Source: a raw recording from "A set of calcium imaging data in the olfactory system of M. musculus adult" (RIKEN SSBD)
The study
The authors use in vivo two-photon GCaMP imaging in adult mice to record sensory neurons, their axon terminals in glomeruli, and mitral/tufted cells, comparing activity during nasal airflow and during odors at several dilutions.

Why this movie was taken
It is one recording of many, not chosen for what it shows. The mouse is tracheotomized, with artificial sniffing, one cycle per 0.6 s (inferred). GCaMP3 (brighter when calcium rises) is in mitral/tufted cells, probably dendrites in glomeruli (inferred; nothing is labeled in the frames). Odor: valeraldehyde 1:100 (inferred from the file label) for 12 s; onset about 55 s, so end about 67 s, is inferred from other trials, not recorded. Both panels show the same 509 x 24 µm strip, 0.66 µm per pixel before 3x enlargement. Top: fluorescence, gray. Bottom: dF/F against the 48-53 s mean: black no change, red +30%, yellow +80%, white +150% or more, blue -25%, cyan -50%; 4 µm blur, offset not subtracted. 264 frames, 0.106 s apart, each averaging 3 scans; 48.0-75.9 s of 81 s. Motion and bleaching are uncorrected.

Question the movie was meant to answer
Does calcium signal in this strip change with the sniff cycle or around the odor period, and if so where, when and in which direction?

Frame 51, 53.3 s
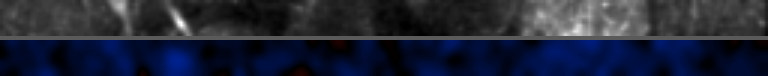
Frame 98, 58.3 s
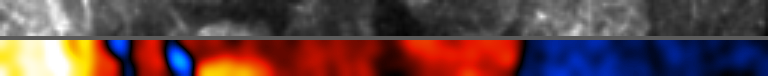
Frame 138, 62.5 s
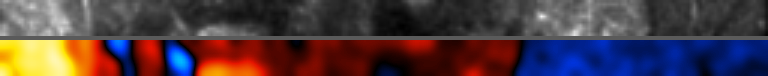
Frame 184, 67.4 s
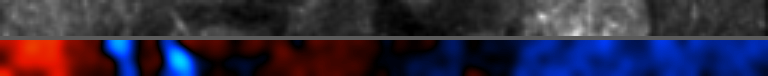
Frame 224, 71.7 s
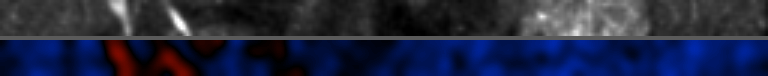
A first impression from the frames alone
Odor advances the sniff phase of a suppressed glomerulus without stopping its rhythm, and the neighboring flank keeps its timing. From earlier measurements in this movie, the domain keeps its 0.60 s cycle during odor. Its mean falls by about 14 points, its peaks lose more than its troughs, and its peaks come about 0.07-0.1 s earlier. The flank is also suppressed (about 10 points) but shifts by no more than about 0.02 s. Suppression and timing change are therefore separable. The summary reports the same shift in all four trials of this field. Late-arriving inhibition that clips each airflow response would give an earlier, smaller peak (inference). Alternatives are weak direct odor action on this glomerulus's receptor, or a surviving early tufted component once later mitral activity is removed. If real, a non-excited glomerulus would carry odor information in its phase.

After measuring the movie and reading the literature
Odor shifts sniff timing in a dimmed glomerulus
In four of four repeat trials of one field, odor dimmed a glomerulus-like patch of mouse olfactory bulb output neurons without stopping its pulse at every sniff, which came about 0.09 s earlier, while the dimmed tissue beside it showed no clear change in timing.

What cannot be tested comes first: there is no airflow trace, no sensory-axon imaging, no inhibition block, no blank trial and only one field. The cause is therefore inference.

What is seen is robust. In four of four trials a bright, glomerulus-like domain dims when valeraldehyde arrives but keeps pulsing at every 0.60 s sniff. Its wave moves earlier by 90-96 ms, against a pre-odor null of -4 to +8 ms. The absolute value depends on the assumed sniff period; the difference from the flank, 69-83 ms, does not. The flank dims by 9-10% and shifts by 10-27 ms, which overlaps its own pre-odor drift of up to 17 ms, so its shift is small and unresolved rather than zero. After odor the domain returns to about -6 ms. The patch also advances, but stays advanced, so drift contributes there. Frame averaging, motion and display scaling could not produce the domain's shift.

The mechanism is less settled. The first reader favored late inhibition that clips each response. The rise and fall advance together, by about 92 and 96 ms, and a shifted, scaled wave fits best in four of four trials. However, when I ran gate models on all trials, a broad gate sparing only an early window, with a free offset and about 0.2 s indicator decay, came close and moved the rise by 80-90 ms. A narrow late clip is disfavored; broad gating is not excluded in steady state. The advance stays flat while amplitude partly recovers, so phase does not simply track suppression depth.

The onset adds evidence. In four of four trials the domain rises 0.14-0.20 of baseline above its predicted trough in the first odor sniff, over five times the largest pre-odor fluctuation, before it dims; the flank does so in none. Suppression alone would not do this under a linear indicator. Yet the mean over that first sniff is not raised, in any trial, and much of the excess is what an earlier wave would give. So an earlier response is seen; extra excitation is not shown. Earlier excitatory input followed by stronger inhibition is my leading inference, at about 55%.

Odor-evoked phase shift itself is known. The probable source, Iwata and colleagues 2017, could not be opened, but PMC12506969 describes it as showing such shifts. The nearest opened paper, PMC7378796, reports mitral spikes advancing about 60 ms with excitatory odors. Left as possibly new is one domain in which net suppression, a stable advance and an early first-sniff rise occur together. Sensory-axon imaging of that glomerulus with an airflow trace would decide.

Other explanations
1. Inhibition that spares only an early window of each sniff, as sole cause (first reader's clipping idea in broad form), about 25%. My earlier claim that gating barely moves the rising edge was too strong. Run in 4 of 4 trials, gate-only models fit worse than a shifted wave (rms 0.013-0.062 against 0.005-0.007), but with a free offset and about 0.2 s decay a gate lasting about 420 of 600 ms reaches rms about 0.011 and moves the rise by 80-90 ms, close to the observed 90-100. So a narrow late clip is disfavored and a broad gate is not excluded in steady state. Against it as sole cause: the first-sniff rise, 4 of 4.
2. Added sniff-locked suppression in steady state, about 10%: raw fluorescence at matched phase is never above pre-odor. Same objection at onset.
3. Sniff or airflow itself shifts at odor onset, about 5%. Against: domain and flank differ by 69-83 ms in 4 of 4 and the domain returns after odor. A common shift of 10-20 ms is not excluded.
4. Motion, bleaching, display or spill, about 1-2%.
5. Slow drift explains part of the patch: it stays advanced after odor (-47 ms), so its shift is not cleanly odor-driven.

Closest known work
Nearest opened: PMC7378796 (passages). Same: putative mitral cells advance spikes with odor by about 60 ms (268.6 to 206.7 ms after inhalation onset). Differs: single-cell recording and excitatory responses, whereas here mean calcium falls.
PMC12506969 (passages): secondary description of Iwata et al. 2017 (no PMC id found, not opened). Same: odor-evoked phase shift of sniff-locked mitral/tufted oscillation. Unknown: whether net-suppressed glomeruli are treated.
PMC8059884 (passages): excitation and suppression sequences within a sniff and across sniffs; suppressive calcium nearly always accompanied by suppressed glutamate input. No phase advance of a suppressed glomerulus in the passages read.
PMC6597857 (passages): inhalation-linked suppression rare there, commoner at 2 Hz inhalation.
PMC8578712 (passages): mitral/tufted suppression persists under CGP35348.
PMC3610170 (passages): no matching result in the passages read.
Left as new, if the source does not show it: in one domain, a net-suppressed response with a stable advance and an early rise in the first odor sniff, beside a suppressed flank without clear shift.

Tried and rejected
Rejected as causes: period error (domain-flank difference unchanged); motion; display artefact (both panels agree); chance shift (pre-odor null); chance onset rise (pre-odor sniff null); phase simply following suppression depth.
Not rejected: broad gating in steady state.
Withdrawn: that gate models move the rise only 20-45 ms (one trial, narrow model set), and that the onset rise shows added excitation (first-sniff mean is not raised).
Excluded as timing references: mid and hot regions, whose pre-odor sniff signal is weak and shifts noisy.
AVERAGING: each frame averages 3 scans (0.106 s, about 5.7 per sniff), which blurs single-sniff timing and limits onset timing to about one frame. It is the same before and during odor, so it cannot create a 93 ms shift averaged over some 18 sniffs. The strip is a single optical section, not a projection; out-of-focus light remains, but the shift steps at the domain edge. The excerpt (48-75.9 of 81 s) limits the post-odor check.

